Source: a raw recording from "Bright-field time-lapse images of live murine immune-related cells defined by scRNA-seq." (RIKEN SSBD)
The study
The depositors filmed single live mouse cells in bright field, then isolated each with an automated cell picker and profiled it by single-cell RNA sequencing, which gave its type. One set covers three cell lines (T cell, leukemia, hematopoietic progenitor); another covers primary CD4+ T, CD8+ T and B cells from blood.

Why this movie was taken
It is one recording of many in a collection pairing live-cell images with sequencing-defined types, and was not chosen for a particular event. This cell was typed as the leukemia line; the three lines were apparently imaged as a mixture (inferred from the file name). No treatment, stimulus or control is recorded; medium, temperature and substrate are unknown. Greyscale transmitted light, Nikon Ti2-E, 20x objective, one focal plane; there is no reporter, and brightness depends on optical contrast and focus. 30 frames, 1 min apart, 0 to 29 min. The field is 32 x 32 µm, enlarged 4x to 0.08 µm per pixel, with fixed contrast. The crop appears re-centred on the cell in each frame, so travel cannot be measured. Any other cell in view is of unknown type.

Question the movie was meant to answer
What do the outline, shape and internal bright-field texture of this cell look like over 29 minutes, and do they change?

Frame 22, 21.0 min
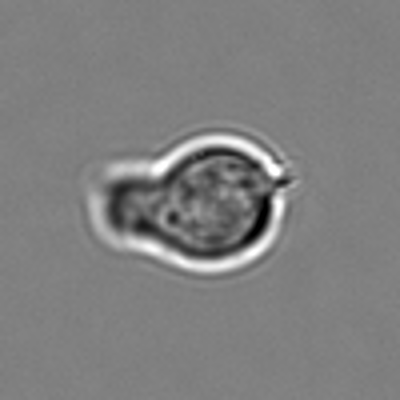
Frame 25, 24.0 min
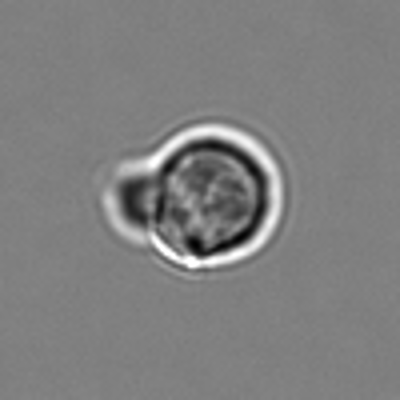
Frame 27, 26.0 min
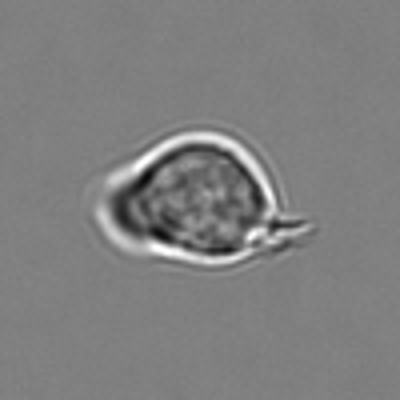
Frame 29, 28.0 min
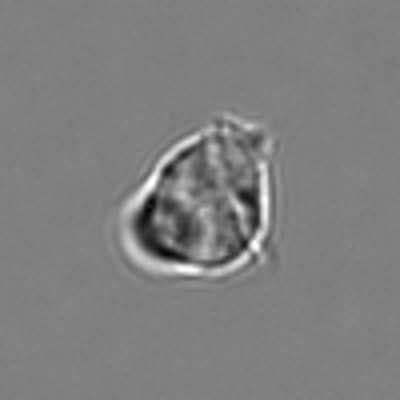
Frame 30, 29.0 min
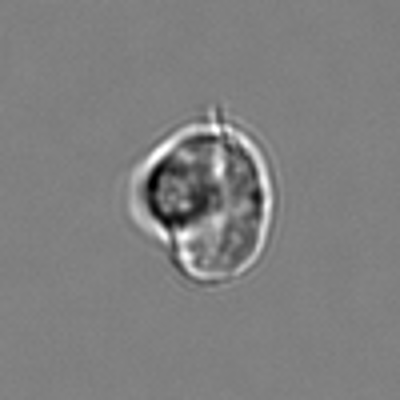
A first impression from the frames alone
Late change of state: the lobe merges into the body and the cell takes on a thinner-looking, subdivided form. Earlier contractions returned the cell to a dark-rimmed round body plus a knob. From 28 min most of the margin loses its thick dark rim, coarse streaks cross the body and the lobe opens into it. At 29 min a compact granular region with a dark curved border sits at the lobe pole, beside a paler, thin-edged bulge. The cell may have begun to flatten or spread. It may instead have tipped so that the raised lobe is seen over the body, or its nucleus and granules may have been packed toward the lobe. The movie stops before the outcome, and a change in focal height could explain part of it.

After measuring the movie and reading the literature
Leukemia cell looks two-part in final minutes
In the last two minutes a mouse leukemia cell loses its rear knob from view and looks split into a dark granular pocket and a pale, ridged part; one other cell of the same line showed a similar look that was gone a minute or two later, so it is more likely a passing pose than a new state, although filming stopped before this cell could show it.

Three tests that would decide the matter cannot be run: later frames of this cell, a focal stack, and a membrane or nuclear marker. What follows rests on one cell and one lookalike.

For most of the movie the cell looks like a polarised amoeboid cell: a dark-rimmed body, a blurred knob at one pole, and brief spikes or veils, mostly opposite. In frames 29-30 the knob is no longer separate, bright ridges cross the body, and a granular disc with a dark inner border lies beside a pale, thin-edged bulge. This is real: coarse interior contrast reaches 26.0 against a median of 13.9, on a steady background without splices. It is less unusual than it looks. Frame 1 has the same contrast and a higher ridge score; the frame 29 ridges do not exceed frame 25 by score; and the loss of dark rim is close to or within values at 1-4 min, which reversed.

A lasting change of state is not supported. A spreading cell should cover more area, yet frame 30 is the smallest of 30 frames, with the halo included (130 um2) or excluded (91 um2, median 110).

A sister cell offers the best comparison. In plate16_19, frames 11-12 show a dark granular disc within a pale, thin-edged body with spikes, at small area (77 and 81 um2); in frame 13 the cell is elongated with a rear lobe again (130 um2). This is one event in 1 of 3 other leukemia movies, matched by eye, and its ridge is not confirmed by score. None was seen in one T-line and one progenitor movie, too few for any claim about lines.

I infer a passing pose, about 60% likely: the lobe is withdrawn or tipped over the body, with folds or sheets on the surface. The nearest paper opened shows HL-60 cells making free-standing lamellae that last about 60 s and are hard to identify in 2D; vesicle-rich uropods are known in leukemia B cells. These make the reading plausible but do not test it here.

Single-plane imaging could itself produce part of this. A raised lobe tipping over the body projects as a disc, and halo width was already narrow from 25 min. The crop, re-centred once a minute, hides travel, and the recording stops before an outcome. Mostly focal change remains about 18% likely. The record describes no behaviour and no paper was found. Left as new is only a bright-field description of a brief appearance; its cause is untested.

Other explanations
1. Mainly a focal-height change (about 18%). For: halo narrow from 25 min; lobe blurred throughout. Against: outline, spikes and partition change within a minute on a stable background; halo-corrected area also falls. Cannot be excluded without a focal stack.
2. Start of flattening or spreading (about 10%). For: pale thin-edged bulge, thinner rim. Against: frame 30 has the smallest footprint of 30 frames, halo-corrected; similar rim loss at 1-4 min reversed; the one sister lookalike reverted. A stable later spread was not filmed.
3. Nucleus or granules packed towards the lobe (about 8%). For: compact disc at that pole. Against: nothing identifies the contents; in the sister cell a similar disc lasts about two frames. Not excluded.
4. Death, engulfment or division (about 4%). Against: active spikes in the last frame; no debris or furrow. Untested by marker.

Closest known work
Nearest: PMC5614560 (opened, passages). HL-60 cells make free-standing lamellar sheets and rosettes, lifespan about 60 s, not easily identified in 2D projections. Same: leukemia-derived amoeboid cell, sheet-like protrusions on a minute scale. Differs: human line, 3D fluorescence; no knob-merging two-part pose.
PMC9763939 (opened, passages): leukemia/lymphoma B lines; vesicles accumulate in the uropod of MEC-1; MAVER-1 and MINO oscillate on the spot with dynamic protrusions. Differs: human, under agarose.
PMC7010256 (opened, passages): 10-38% of CLL cells polarise spontaneously, filmed every 110 s. Differs: this pose is not described in the passages read.
PMC2808253 (not opened; abstract): uropods are lost when T-cell microtubules are disrupted; a lead only.
What is left as new: only a bright-field description of the brief two-part appearance in 1 cell, with 1 lookalike.

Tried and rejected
Dark-rim loss as a marker of a new state: comparable values at 1-4 min reversed. Area growth as a test of spreading: area falls, also after halo correction. Coarse contrast as a specific marker: it also flags frame 1 and lens-like rings in plate11_33 frames 8-9. Ridge score as a marker: fails for frame 29 and for plate16_19 frames 11-12, and flags frame 1, so the sister match rests on the disc, small area and the eye. Small footprint linked to coarse contrast: Spearman -0.53 in the main movie (-0.42 without the last two frames), but -0.17, p = 0.37, in plate16_19. Splice or exposure fault: none found.

